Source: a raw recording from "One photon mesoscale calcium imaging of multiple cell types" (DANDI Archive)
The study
The collection holds widefield (mesoscale) calcium imaging of the dorsal cortex of mice with GCaMP6 in excitatory neurons, or in PV, SOM or VIP inhibitory interneurons. Excitatory-neuron mice were imaged awake and under anaesthesia, the interneuron lines awake, so that cortex-wide activity can be compared across brain states and cell types.

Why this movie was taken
It is one recording of many, of mouse SLC10 under anaesthesia, with GCaMP6 in excitatory neurons; an awake recording of the same mouse is also in the set. No stimulus or behaviour is recorded. Both hemispheres are seen from above, front at the top. Left: fluorescence at 470 nm excitation, vessels dark. Right: 470 nm dF/F minus 395 nm dF/F (the largely calcium-insensitive reference), each against the pixel's median in this clip; brighter is more calcium, black -4.0%, white +4.1%. Signals are pooled; single cells are not resolved. Imaging was 10 Hz per wavelength, with 3 raw frames averaged into each of 200 frames, 0 to 59.7 s, an excerpt of a longer run. The right panel is smoothed; no motion or bleaching correction. Vessel-shaped changes and flicker outside the brain are residual blood or movement signals. Scale not reliably recorded.

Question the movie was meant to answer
How does the pooled calcium signal of excitatory neurons vary across the dorsal cortex and over time under anaesthesia?

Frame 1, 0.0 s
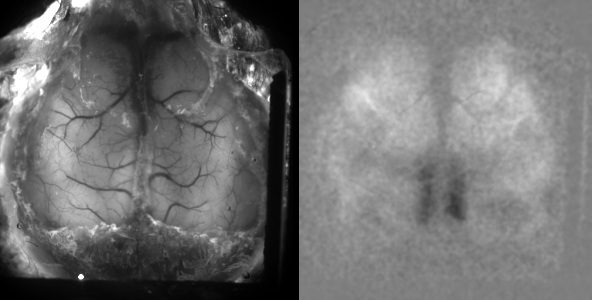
The dorsal cortex of both hemispheres is in view from above, from the frontal motor areas back through somatosensory cortex to the visual and retrosplenial areas, with the superior sagittal sinus along the midline. Its excitatory neurons carry GCaMP6, which brightens when spiking lets calcium in, so each pixel pools many cell bodies, dendrites and axons, probably weighted toward the upper layers. These neurons excite one another locally, project between areas, link the hemispheres through the corpus callosum and exchange input with the thalamus. In other work, many anaesthetics shift this network toward slow alternation between active up states and silent down states, often travelling as waves. With no stimulus recorded, the movie probes what the network generates by itself.

At this moment the cortex is divided front to back. Frontal, motor and anterior somatosensory areas are clearly raised, about 1.4–2.2% above their clip median, while retrosplenial cortex is modestly low, about 0.8–1.3% below its own, as paired dark strips flanking the midline, deeper in one hemisphere. The near mirror symmetry suggests coordination through callosal or shared thalamic input. The strips do not follow the branching vessels, which favours a neural origin, probably a local lull in retrosplenial firing. One frame cannot show whether this is a passing phase of a slow rhythm.

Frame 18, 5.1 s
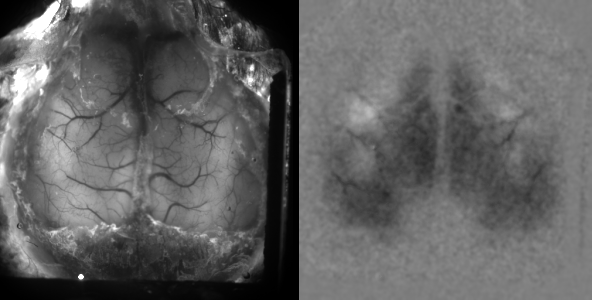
The excitatory network cycles through mirror-paired activity patterns, each replaced within about a second, then fires a strong posterior burst and collapses behind it. Calcium first shifts from frontal cortex into a medial motor and somatosensory band (0.6–0.9 s). By 2.4 s that medial territory has dropped into paired lows, while lateral somatosensory and visual areas rise around it. Visual cortex is then active almost alone in both hemispheres (3.3 s) and peaks at 3.9 s as neighbouring posterior areas join. The activity returns at 4.5 s and by 4.8 s most of somatosensory, visual and retrosplenial cortex is raised, retrosplenial cortex by nearly 4%. Now, 0.3 s later, medial and posterior cortex, visual areas included, sit below their medians, with only small anterolateral somatosensory patches still raised.

The first retrosplenial lull deepened at 0.3 s and had lifted by 0.6 s, so it was a passing phase. The step from the broadest activity so far into a low fits an up state ended by adaptation, synaptic depression or inhibition, with callosal or thalamic links probably keeping the hemispheres aligned. The turnover seems fast for blood flow alone, though the thin dark branches are residual vessel signal. The sampling is too coarse to separate travelling waves from areas switching in sequence.

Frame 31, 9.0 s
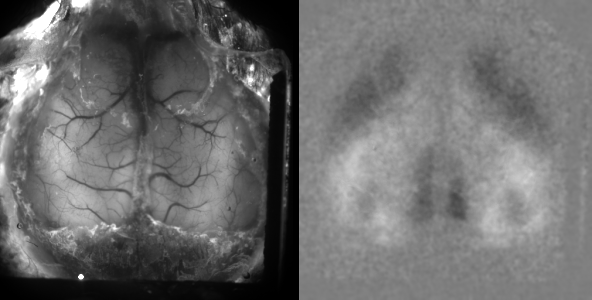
Retrosplenial cortex fires a strong, nearly isolated burst while almost all other cortex is quiet, showing how independently one region can be recruited. At 5.4 s the low left by the 4.8 s burst is deepest in retrosplenial and visual cortex, and an anterolateral arc is still raised. Calcium then starts rising at the posterior medial edge, more in one hemisphere (5.7 s), and by 6.3 s both retrosplenial areas are about 3.3% above their medians. Meanwhile the low spreads into frontal cortex, so that from 6.0 to 6.6 s roughly 75–85% of the cortex is down, frontal areas by about 2%. By 7.2 s retrosplenial cortex is below its median too. At 7.5 s a mirror-paired frontal-to-anterolateral arc lights up in front of a deep retrosplenial and visual low, then activity shrinks to lateral somatosensory patches (7.8 s).

The drop after the burst would fit a down state brought on by adaptation currents, synaptic depression or inhibition. Visual cortex had stayed low since 5.1 s, yet it deepens together with retrosplenial cortex, so lost common drive is possible. Recovery is quick: retrosplenial cortex is raised again by 8.1 s, lateral visual areas by 8.4 s, and now activity occupies posterior somatosensory and visual cortex, leaving retrosplenial and anterolateral frontal areas low. The early one-sided rise, and a weaker response on the other side at 6.6 s, hint that one hemisphere led, with the other perhaps recruited through the callosum.

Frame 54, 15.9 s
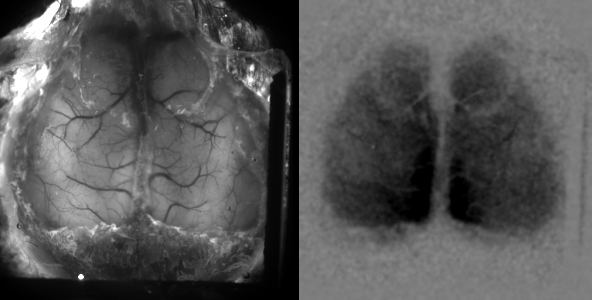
The excitatory network drops from a strong posterior burst into a cortex-wide quiet state within 0.6 s, with both hemispheres now well below their medians from frontal to visual areas and retrosplenial cortex at the bottom of the scale. Before this, activity was held in retrosplenial and adjoining cortex (9.6–10.2 s), spread broadly through medial cortex (10.5 s), and passed to visual cortex (11.7–12.3 s) before fading to near median by 12.6 s. At 13.5 s the hemispheres briefly disagreed, with visual cortex low on one side and raised on the other, so interhemispheric coupling biases the pattern without enforcing it. At 14.1 s retrosplenial cortex was deeply low while a frontal-to-lateral arc was strongly active. Retrosplenial and visual cortex then built to a peak at 15.3 s, and by 15.6 s posterior and medial cortex was already falling ahead of the front.

This breadth suggests a synchronized down state, probably from withdrawal of shared recurrent and thalamic drive onto posterior circuits that had just fired; in other work, mean cortical calcium under deep isoflurane alternates between up and down states (PMC11116703). Tissue outside the cortex hardly changes, the sinus dims less than the cortex, and the vessels do not shift, which argues against an illumination dip or movement. Incompletely corrected blood absorption could still alter its depth.

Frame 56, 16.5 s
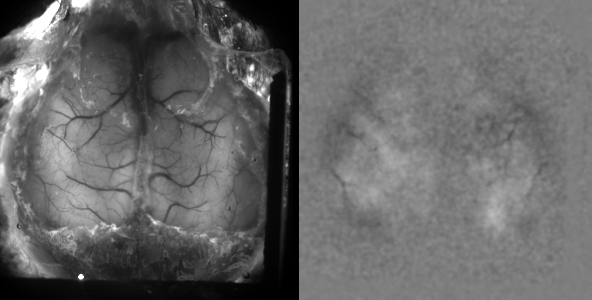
The excitatory network leaves the cortex-wide quiet state almost as quickly as it entered, climbing back to around median within 0.6 s. At 16.2 s calcium has partly recovered in nearly every area. Lateral somatosensory cortex is closest to baseline, while retrosplenial cortex, where the drop was deepest, remains lowest. By 16.5 s that low is gone and modest new activity appears, but not as a mirror image: one hemisphere favours somatosensory cortex and its posterior border, the other a focal patch in visual cortex.

This fits a brief down state ending in a broadly shared up transition, perhaps driven by the thalamus or by recurrent excitation as inhibition and adaptation wane. Local circuits probably then shape which areas gain most, so common timing need not impose a common pattern. The rapid reversal makes a slow blood-volume change an unlikely main cause, and the vessels stay in place throughout, so movement does not explain it either, though lateral vessel traces persist.

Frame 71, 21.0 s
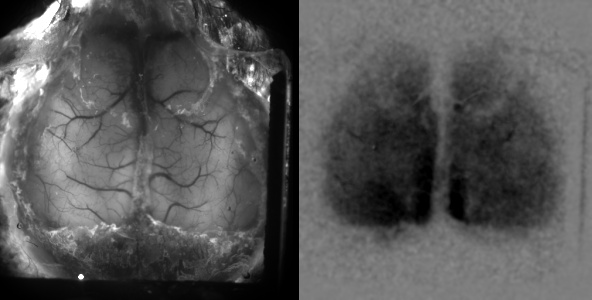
The excitatory network has fallen into a second cortex-wide quiet state, about 5 s after the first and equally deep, after resuming mirror-paired activity in between. Retrosplenial cortex dips at 17.4 s, then visual and lateral somatosensory areas rise together (18.0 s). Medial and posterior cortex drops at 18.3 s, and by 18.6 s retrosplenial cortex is strongly raised as visual activity weakens. Paired lateral somatosensory patches stand out over a posterior low at 19.2 s, activity then extends into a frontal-to-anterolateral arc by 19.8 s, and at 20.4 s the arc persists with a low band behind it. This forward succession, with quiet following activity, fits a travelling wave leaving fatigued circuits behind, although sequential thalamic drive could look similar.

Retrosplenial cortex and visual cortex of one hemisphere were raised at 20.4 s, yet both are low at 20.7 s while frontal areas are still near median; 0.3 s later the front is down too. The fall therefore runs from back to front, as at 15.6–15.9 s. Local fatigue after activity could start it, but its reach suggests that shared drive was also lost. Such silence may expose the calcium floor beneath ongoing activity. Two collapses do not establish a rhythm. Edges outside the brain dim in proportion to the cortex while the vessels stay in place, as scattered cortical fluorescence would do, so they are not a sign of movement.

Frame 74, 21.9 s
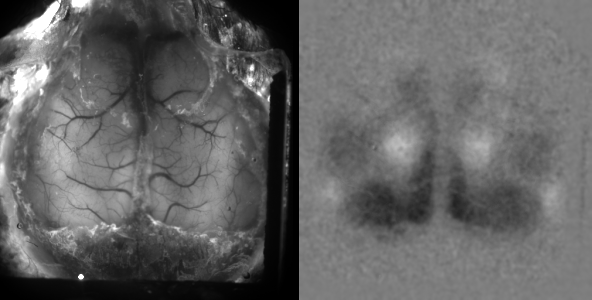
The excitatory network leaves its second quiet state from back to front, and posterior cortex falls silent again almost at once. At 21.3 s most areas remain deeply low and frontal cortex has darkened further, but calcium is already returning at the posterior medial edge of both hemispheres, where the 5.7 s rise also began. By 21.6 s posterior and medial cortex are near or slightly above median while anterolateral areas stay low. Now paired foci in medial somatosensory or adjoining parietal cortex are active, with small spots at the posterolateral margins, while visual and retrosplenial areas have dropped again.

This spatial order supports a travelling up state, probably spread by recurrent and long-range excitation, with adaptation or inhibition quieting tissue behind it; sequenced thalamic drive remains possible. At 16.2 s retrosplenial cortex instead lagged, so the exit route is not fixed. The orderly, mirror-paired progression is hard to explain by movement alone.

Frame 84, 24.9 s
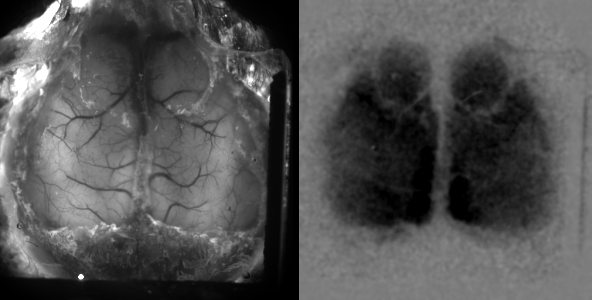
The excitatory network drops into a third cortex-wide quiet state, apparently the deepest yet, with retrosplenial cortex again lowest. First, the forward wave completes: by 22.5 s the medial somatosensory foci have become paired lows while activity fills a frontal-to-anterolateral arc, supporting a travelling up state with a refractory wake. Retrosplenial cortex rises at 22.8 s and is deeply low by 23.4 s. Anterior and lateral visual areas are active together at 23.7 s, then the front dims while visual cortex stays up (24.0 s) and activity shifts medially into retrosplenial cortex (24.3 s), perhaps along visual–retrosplenial connections. At 24.6 s frontal, anterolateral and somatosensory cortex is already deeply low and retrosplenial cortex only modestly so; by 24.9 s all of it is down.

This collapse therefore takes the front first, opposite to the first two, so silence has no fixed route. Retrosplenial activity preceded all three collapses, but the burst at 22.8 s was followed only by a local low, so it is not a sufficient trigger. Probably, loss of shared drive meets circuits already partly fatigued. Spacings of about 5 and 4 s suggest recurrence without a fixed period. The vessels do not shift and the sinus dims less than the cortex, so movement or uniform dimming is unlikely, though some blood absorption may remain.

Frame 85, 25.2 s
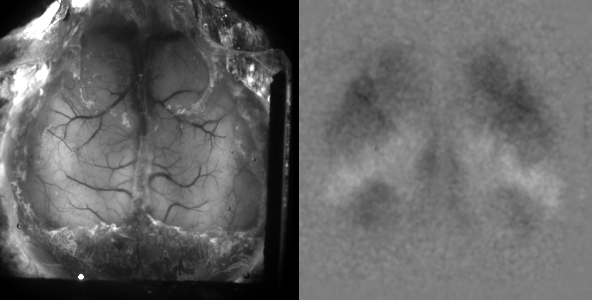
The excitatory network leaves its third quiet state within one 0.3 s sample, and activity returns first in a mirror-paired oblique band. The band runs from medial parietal cortex to the lateral border between somatosensory and visual areas, where calcium now slightly exceeds its median. Frontal and anterolateral somatosensory cortex have only partly recovered, visual cortex keeps a paired low, deeper in one hemisphere, and retrosplenial cortex has climbed from the floor to just below median.

This looks like a broad release from silence with a local pattern on top, probably a shared thalamic or callosal trigger acting on circuits of differing readiness. Visual and retrosplenial areas fired just before the collapse, so lingering adaptation could explain why they lag. The starting site differs from both earlier exits; in other work on anaesthetised rats, activity after suppression also starts at shifting local foci and is facilitated by the thalamus (PMC7835516).

The vessels keep their position as the cortex recovers, so movement does not account for the jump, and the paired band follows neither vessels nor edges.

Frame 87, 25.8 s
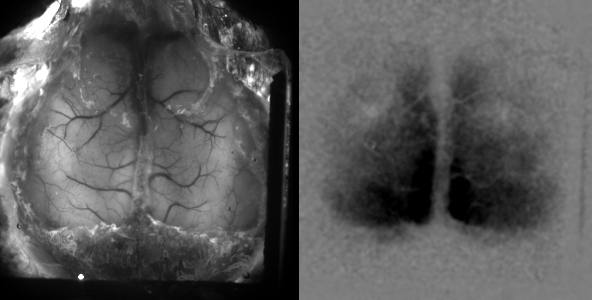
The excitatory network relapses into silence only about 0.9 s after the third collapse, but this time mainly in posterior and medial cortex. By 25.5 s anterolateral cortex has recovered to around its median while retrosplenial and visual areas sink further and the oblique band fades, persisting best along the lateral border of one hemisphere. Within another 0.3 s the band is gone, retrosplenial cortex is at the floor, and the low reaches through medial somatosensory into medial frontal cortex. Anterolateral somatosensory areas alone stay near median, with faint paired foci.

The forward shift of residual activity resembles the wave after 21.3 s, with quiet behind it, though here the wave is weak. Probably the 25.2 s recovery never recruited posterior circuits still fatigued from their 24.0–24.3 s activity, so they slipped back. Retrosplenial cortex was already low beforehand, so its activity is not a consistent prelude to collapse. The uneven pattern, with vessels unshifted, favours neural silence over movement or a general change in light.

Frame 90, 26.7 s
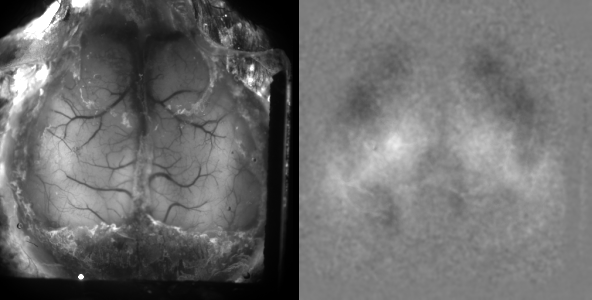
The excitatory network completes a fourth cortex-wide quiet state, which spreads from back to front, then leaves it abruptly. By 26.1 s the anterolateral somatosensory foci are gone and frontal cortex is sinking. By 26.4 s frontal areas are lower still, while the low in anterior retrosplenial cortex is already easing slightly. Within the next 0.3 s, calcium returns in a mirror-paired oblique band from medial somatosensory and parietal cortex to the lateral somatosensory–visual border, with its strongest focus in one hemisphere.

This nearly repeats the 25.2 s exit, suggesting a preferred, though not fixed, starting territory, perhaps set by thalamic drive or strong recurrent excitation. Visual and retrosplenial areas are now nearer median than at 25.2 s, as expected if longer rest relieved their fatigue. Frontal and anterolateral areas, the last to fall silent, remain lowest, also consistent with adaptation. Averaged over the cortex, calcium climbs by nearly 3% in 0.3 s with no shift of the vessels, too abrupt for a slow blood-volume change to be the main cause.

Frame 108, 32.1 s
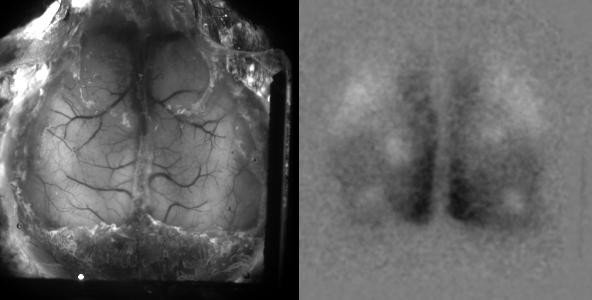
The excitatory network resumes its mirror-paired patchwork after the fourth quiet state, with visual and retrosplenial cortex often out of step, then slips into a posterior and medial low. Activity passes from the oblique band to anterolateral foci (27.0–27.3 s) and into retrosplenial cortex by 27.6 s. By 28.5 s retrosplenial and visual areas are both low, while the lateral somatosensory–visual border is raised. At 29.4 s visual cortex is strongly active while retrosplenial cortex is low. By 30.0 s retrosplenial cortex is up instead, and after a broad somatosensory and posterior rise (30.3 s) it stays up over a paired visual low (30.6 s). The two rise together at 30.9 s, then part again at 31.2 s, visual cortex up, more in one hemisphere. Shared drive alone cannot explain this shifting relation; differing thalamic inputs or local recovery probably contribute.

Posterior cortex rises once more (31.8 s), and now a low runs from retrosplenial into medial frontal cortex and across much of visual cortex, sparing anterolateral areas and small paired foci. This resembles 25.8 s, so it is a partial down state, probably in circuits left fatigued or without drive. Frontal-to-anterolateral cortex stayed below median from 29.7 to 31.5 s while posterior patterns turned over every 0.3–0.6 s, so front and back are only loosely coupled here.

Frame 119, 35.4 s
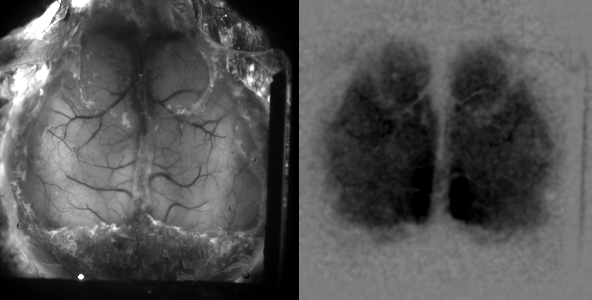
The excitatory network enters a fifth cortex-wide quiet state after activity sweeps through anterior cortex and then returns posteriorly. A mirror-paired frontal-to-anterolateral arc is already strong at 32.4 s, over a retrosplenial and visual low. Retrosplenial cortex recovers to about median by 32.7 s, and the arc peaks again at 33.0 s. By 33.3 s it is weakening at the front and strongest laterally, as retrosplenial cortex dips again, more in one hemisphere. The arc breaks up at 33.6 s, activity passes to medial somatosensory and retrosplenial cortex (33.9 s), and the anterolateral territory is low by 34.2 s, consistent with adaptation. Retrosplenial and lateral visual areas are then active together (34.8 s), so their opposition is not fixed. At 35.1 s frontal and lateral cortex is deeply down with visual and medial patches still partly spared, and by 35.4 s everything is low.

Posterior activity over a dim anterior cortex also preceded the 24.9 s collapse, which likewise took the front first, so fatigued anterior circuits may make the network easier to silence when shared drive fails. The roughly 9 s since the fourth quiet state argues against a regular rhythm. Retrosplenial cortex again falls furthest, perhaps because it has more ongoing activity to lose. The vessels do not shift during the drop, so movement is an unlikely cause.

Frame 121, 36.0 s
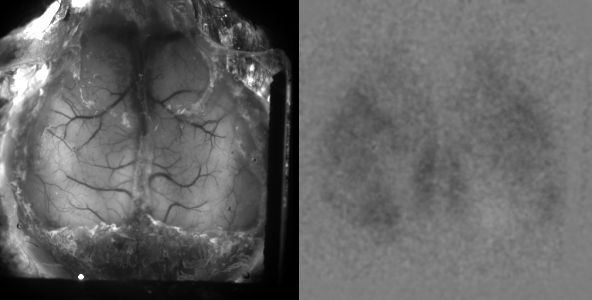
The excitatory network holds its fifth quiet state for another 0.3 s, then leaves it almost everywhere at once, without the strong paired band that marked the 25.2 and 26.7 s exits. At 35.7 s calcium has eased only slightly, mostly outside retrosplenial cortex, which stays at the floor in both hemispheres. By 36.0 s most areas sit only about 0.5–1% below their medians, with frontal cortex nearer baseline and lateral somatosensory and retrosplenial cortex a little lower. Visual cortex is uneven, low in one hemisphere and at median or slightly raised posteriorly in the other.

This fits a shared release, probably from returning thalamic or recurrent drive, that lifts circuits toward ordinary activity without igniting a wave. The visual mismatch again suggests that common timing leaves room for local readiness. Retrosplenial cortex, active just before the collapse, may lag through adaptation. The recovery, about 1.7% in 0.3 s, occurs without any shift of the vessels, so movement is an unlikely explanation.

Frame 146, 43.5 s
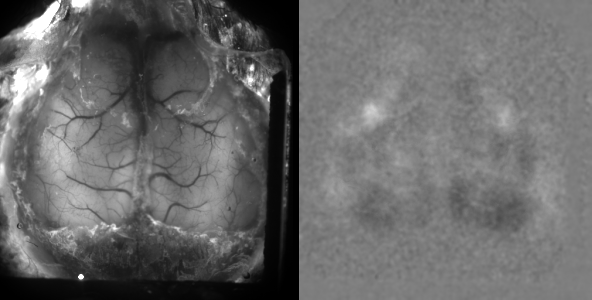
The excitatory network alternates regional lows, first in anterior and then in posterior cortex, before a sixth cortex-wide quiet state. By 37.2 s paired lows cover frontal and lateral somatosensory areas while calcium is modestly raised beside the midline. These lows deepen by 38.4 s, sparing retrosplenial cortex. Retrosplenial cortex then drops sharply (39.0 s), and paired medial somatosensory foci appear briefly (39.3 s). At 39.6 s the anterior lows are shrinking forward as parietal cortex recovers and visual areas dip. By 40.8 s the pattern has reversed, with anterior cortex raised over a posterior low. The low then advances: retrosplenial cortex is at the floor and the front is sinking by 41.1 s, and at 41.4 s more than 90% of the cortex is down. This back-to-front order suggests that a regional down state, probably through fatigue or lost thalamic drive, can grow into a global one.

As calcium returns, the oblique somatosensory–parietal band leads again (42.0–42.3 s) while retrosplenial cortex is still silent, so this territory led the exit from a global low for a third time. Activity then moves forward to strong paired anterolateral somatosensory foci, which peak at 43.2 s. Now only their remnants persist, retrosplenial cortex has largely recovered, and visual cortex stays low, deeper in one hemisphere. The forward shift fits a travelling wave, though sequential thalamic drive could look similar.

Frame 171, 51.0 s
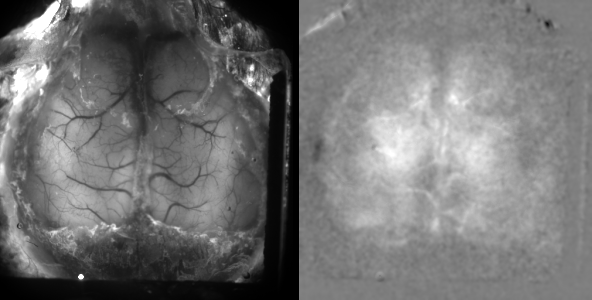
The excitatory network moves from fast regional alternation into the broadest rise so far. At 44.7 s medial and posterior cortex is quiet, sparing paired visual foci. Lateral somatosensory cortex then fires strongly in both hemispheres over a deep retrosplenial and visual low (45.6 s), and by 45.9 s that activity fades while the frontal-anterolateral arc and the back of visual and retrosplenial cortex stay low. Between 47.4 and 48.3 s medial and lateral cortex swings between rises and lows from one 0.3 s sample to the next, so the true rhythm is probably faster than the sampling shows. Retrosplenial and visual cortex is low again at 49.2 s. Medial somatosensory cortex then rises, more in one hemisphere, beside paired lateral lows (49.8 s), and frontal cortex joins in a broad rise at 50.1 s that partly lapses at 50.4 s. Now about three quarters of the cortex is raised, strongest in the same medial territory, with retrosplenial cortex less so.

This probably reflects strong shared thalamic or recurrent drive recruiting territory already becoming active, perhaps a brief arousal. Unlike the collapses, it coincides with a real if very small displacement: vessel outlines appear and a bright structure beside the head changes abruptly. That may be a twitch or breath accompanying arousal, and it adds uncertainty to the size of the rise, though medial somatosensory cortex was already building before it.

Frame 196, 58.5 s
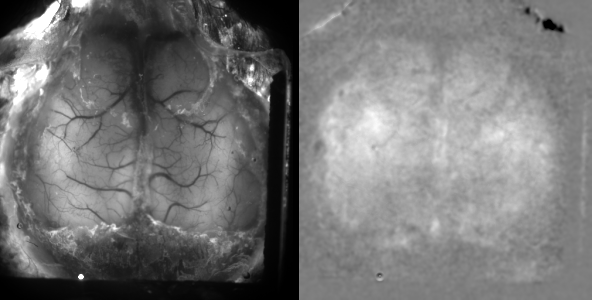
The excitatory network keeps producing mirror-paired local activity on a raised baseline that is interrupted by returns toward median. Medial somatosensory foci grow to about 4% above median at 52.2–52.5 s, at first more strongly in one hemisphere, with visual foci behind them and retrosplenial cortex the least raised. The foci shrink from 53.1 s into a broader, more even rise. At 54.9–55.5 s the whole cortex sinks to about its median, with a shallow paired retrosplenial low, and then rises again by about 1.2% in 0.3 s (55.8 s). At 57.3 s the same medial somatosensory territory holds paired troughs, and now activity has moved to anterolateral and lateral somatosensory cortex, again favouring one hemisphere.

The peak followed by a trough in one place fits local up and down states, probably shaped by adaptation or changing thalamic drive. The dip is much shallower than the earlier quiet states, and no cortex-wide silence occurs in this interval. Lighter anaesthesia or arousal could keep the network more active. The mark of displacement outside the brain persists from 51.0 s, even while the cortex is back at median (55.2 s), so a shifted position alone cannot set the baseline. Blood signal could still contribute, so the cause of the raised level remains uncertain.

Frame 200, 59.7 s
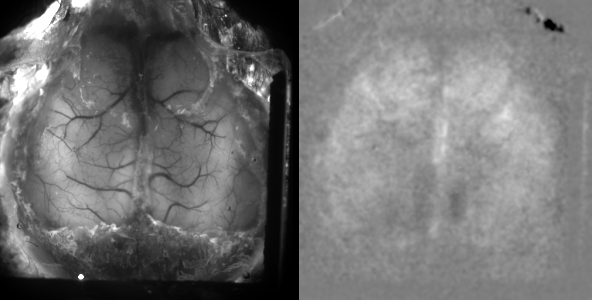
The excitatory network moves activity from somatosensory into frontal cortex while retrosplenial cortex sinks back to its median. The lateral somatosensory foci weaken by 58.8 s as retrosplenial cortex falls behind its neighbours and visual cortex rises, mainly in one hemisphere. By 59.1 s the activity is nearly even, then frontal and lateral somatosensory areas rise on both sides (59.4 s). Now a mirror-paired frontal-to-anterolateral arc is active, about 1.6% above median, while medial somatosensory cortex has dimmed and retrosplenial cortex is lowest, a little lower in one hemisphere.

This order fits a weak forward-travelling up state followed by adaptation, but the near-even gap at 59.1 s leaves separate, thalamically driven events equally plausible. The clip ends with a front–back division like the one at 0.0 s, although retrosplenial cortex is now near its median instead of below it. This suggests that the network revisits preferred configurations, probably set by its connectivity, without a fixed cycle. The bright midline strip lies over the sinus and the displacement mark persists, so blood or displacement may still lift the baseline.

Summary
Cortical excitatory neurons excite one another locally, across areas and through the callosum, and exchange input with the thalamus. Under anaesthesia, this network formed mostly mirror-paired patterns that changed within about a second, often within 0.3–0.6 s. Retrosplenial cortex was low at 0.0 s, joined a broad posterior burst at 4.8 s, burst again at 6.3 s while almost all other cortex was down, and was low by 7.2 s. Activity sometimes moved from posterior or medial cortex to a frontal-to-anterolateral arc (21.3–22.5, 42.3–43.2 s), as expected of a travelling up state.

Calcium fell across nearly the whole cortex six times, near 15.9, 21.0, 24.9, 26.4, 35.4 and 41.4 s, usually returning to near median within 0.3–0.6 s. Four of these falls took the back first (15.6, 20.7, 25.8, 41.1 s) and two the front (24.6, 35.1 s). They resemble down states, probably from lost shared drive meeting fatigued circuits; several followed posterior activity by 0.6 s. Vessels did not shift during them, and edges outside the brain dimmed in proportion to the cortex, as scattered fluorescence would, so movement is an unlikely cause. From 51.0 s the baseline was mostly raised, apart from a return to median near 55.2 s, and at 59.7 s a front–back division returned.

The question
The movie answers this partly. Excitatory calcium varied by region, with retrosplenial, visual, somatosensory and frontal areas changing separately, yet usually in both hemispheres (0.0, 6.3, 29.4, 59.7 s). Cortex-wide lows, irregularly spaced about 1.5–9 s apart, were superimposed (15.9–41.4 s). The 25.8 s and 36.0 s frames show a regionally uneven decline and recovery, while 13.5 and 16.5 s show the hemispheres disagreeing.

The regional patterns and the timing of the global lows are the firmer results. Some residual blood signal may alter the depth of the lows, and the late rise is uncertain because a small real displacement began with it at 51.0 s. Values are relative to each pixel's median, so low calcium does not prove silence, and sampling every 0.3 s hides faster waves. An awake recording of the same mouse also shows mirror-paired patterns and a few shallower cortex-wide lows, so neither feature by itself marks anaesthesia.

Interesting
1. Retrosplenial cortex often departed from its neighbours, with bursts (6.3 s) and deep lows (7.5, 25.8 s), and its two sides stayed closely matched. In other work its two sides dominate shared activity under deep isoflurane (PMC11116703). It may have its own thalamic drive or stronger adaptation. I am fairly sure of the pattern, unsure of the cause. Record retrosplenial cortex and anterior thalamus together, then silence that thalamic input.

2. An oblique somatosensory–parietal band led three of six recoveries (25.2, 26.7, 42.0–42.3 s). It may be a preferred, easily excited territory, although in anaesthetised rats starting sites shift from event to event (PMC7835516). Confidence is moderate, given three cases. Map starting sites at full frame rate over the whole run, then inhibit the band optogenetically and look for delayed recovery.

3. The hemispheres usually matched but could disagree, most clearly in visual cortex (13.5, 39.0 s), and the retrosplenial rise at 5.7 s was stronger on one side. Shared timing may leave room for local readiness. I am fairly sure of the mismatches, less sure that one side leads. Measure interhemispheric lags, then block callosal transmission with movement and blood flow monitored.

